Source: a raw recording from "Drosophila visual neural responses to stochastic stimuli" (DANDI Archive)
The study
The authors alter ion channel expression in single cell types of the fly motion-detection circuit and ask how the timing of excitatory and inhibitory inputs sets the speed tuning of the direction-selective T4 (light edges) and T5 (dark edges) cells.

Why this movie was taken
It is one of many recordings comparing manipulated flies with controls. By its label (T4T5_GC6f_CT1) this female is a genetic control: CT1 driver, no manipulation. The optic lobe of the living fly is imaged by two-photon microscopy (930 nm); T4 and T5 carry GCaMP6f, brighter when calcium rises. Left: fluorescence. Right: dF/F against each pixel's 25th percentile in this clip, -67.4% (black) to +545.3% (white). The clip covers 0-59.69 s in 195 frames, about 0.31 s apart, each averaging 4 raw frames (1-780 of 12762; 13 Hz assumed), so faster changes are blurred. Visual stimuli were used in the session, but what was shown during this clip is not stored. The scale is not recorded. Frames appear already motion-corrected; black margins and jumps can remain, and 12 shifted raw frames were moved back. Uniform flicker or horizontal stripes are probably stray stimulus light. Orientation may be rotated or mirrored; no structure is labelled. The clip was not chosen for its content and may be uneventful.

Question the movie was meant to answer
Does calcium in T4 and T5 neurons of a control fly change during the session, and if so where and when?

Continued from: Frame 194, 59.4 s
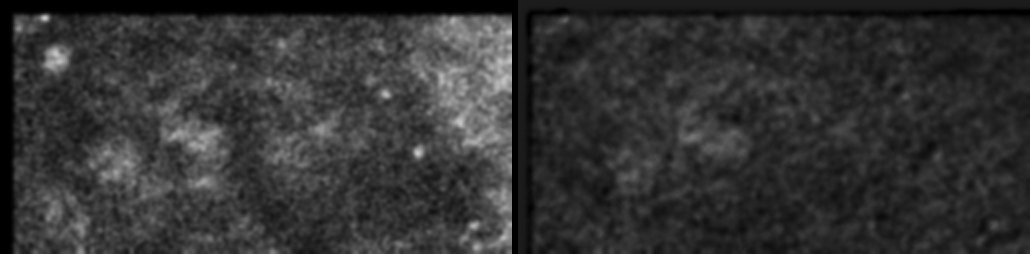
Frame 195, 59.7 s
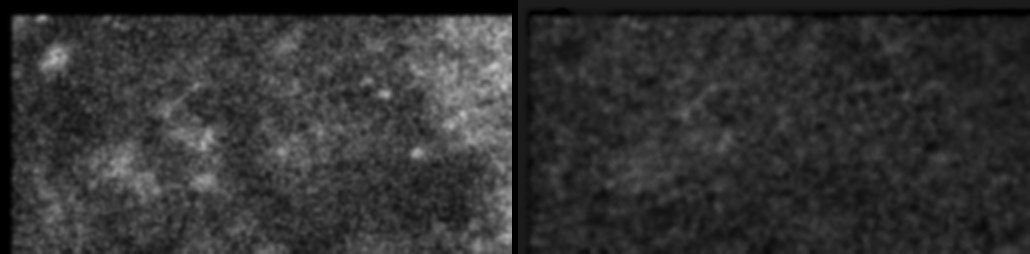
The fifth T4 and T5 response is still in progress as the clip ends. The bead-like group has dimmed by roughly a quarter since 59.4 s but remains above its resting level, while the neighbouring arbor group holds its signal, more diffuse and extended toward the lower edge. The first-recruited group falling first fits drive moving between columns, but no new region clearly lights up, so direction remains unresolved. The background light has not yet reached the level of the two earlier bright phases, so the sweep is probably unfinished.

A thin oblique process appears beside the fading group as the compact body elongates slightly. Depth movement may account for part of this and for the patch's new outline; neurite calcium remains possible.

Over the minute, calcium in these control cells changed in brief regional episodes roughly 10 to 13 s apart, each while the background light was rising or around the time it fell, with rest while it was steady. The third, sweeping toward the upper edge of the field, was the strongest; the fifth, cut off by the end of the clip, was among the weakest. Moving bright and dark edges, shown alternately, would explain this pattern.

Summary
T4 and T5 compare excitatory and inhibitory inputs from neighbouring points in visual space, so each cell depolarizes most, and admits calcium, for one direction of motion. Their retinotopic arrays turn a moving edge into activity that travels through neighbouring cells. In this control fly they rested near baseline and showed five regional calcium episodes.

The first (10.8 to about 15 s) and second (23.4 to about 28 s) moved away from the upper edge of the imaged field. The third (33.2 to 36 s), the strongest, and the weaker fourth (46.2 to 48 s) ran the opposite way. The fifth (56.3 s to the end) had no clear direction and was cut off. A central region usually responded more faintly in parallel.

A uniform background, added equally over bright and dim tissue and therefore probably stray screen light, rose at about 7.5, 32 and 56 s and fell from about 20 and 47 s, with a similar course in three other control flies. Episodes 1, 3 and 5 came with rising light, so they are probably T4 responses to bright edges; episode 2, and less tightly 4, came with falling light, probably T5 and dark edges. While the light was steady the cells were quiet.

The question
Yes: T4/T5 calcium changes in local patches, chiefly in two neighbouring strips between the compact body and the central neuropil, more weakly in the central neuropil itself. The movie answers where and when clearly for the first four episodes: for example the bead cluster at 34.2 s rises severalfold in raw fluorescence and dF/F, whereas 18 and 43.4 s show rest. Smaller changes come earlier, in a spot at 4 to 5 s and in a diffuse glow at 8.3 s. The fifth is real but incomplete. The answer is partial, because the stimulus is inferred from stray light, layer and cell type are unlabelled, some movement occurs, and one minute cannot represent the session.

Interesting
1. Direction of travel and place go together. Episodes 1 and 2 share one strip and 3 and 4 share a neighbouring one, although the light changed in opposite senses within each pair. In other work T4 and T5 with the same preferred direction end in the same lobula plate layer (PMC5582866), so these are probably two adjacent layers. Another control fly also reversed its travel between the second and third episodes. Confidence is high for the reversal and moderate for layers. Test: present edges in known directions and map each pixel's tuning with a layer marker.

2. A fan of neurites lit up each time the light began to rise (about 8, 32 and 56 s), in similar outline and before the sweep, while landmarks stayed sharp. It may carry calcium from cells answering the first brightening, elsewhere in the map. Confidence is moderate that it is calcium, low on its source; it was also faintly lit at the start and brightened in some sweeps. Test: label single cells sparsely and present edge onsets at different places.

3. Oblique rows of processes beside the compact body were clearest in the two episodes linked to falling light, travelling away from the body in the second and toward it in the fourth. They were weaker in the first and not seen in the third. They could be T5 processes. Confidence is moderate for the travel, low for identity. Test: image with T4- and T5-specific drivers in a volume.

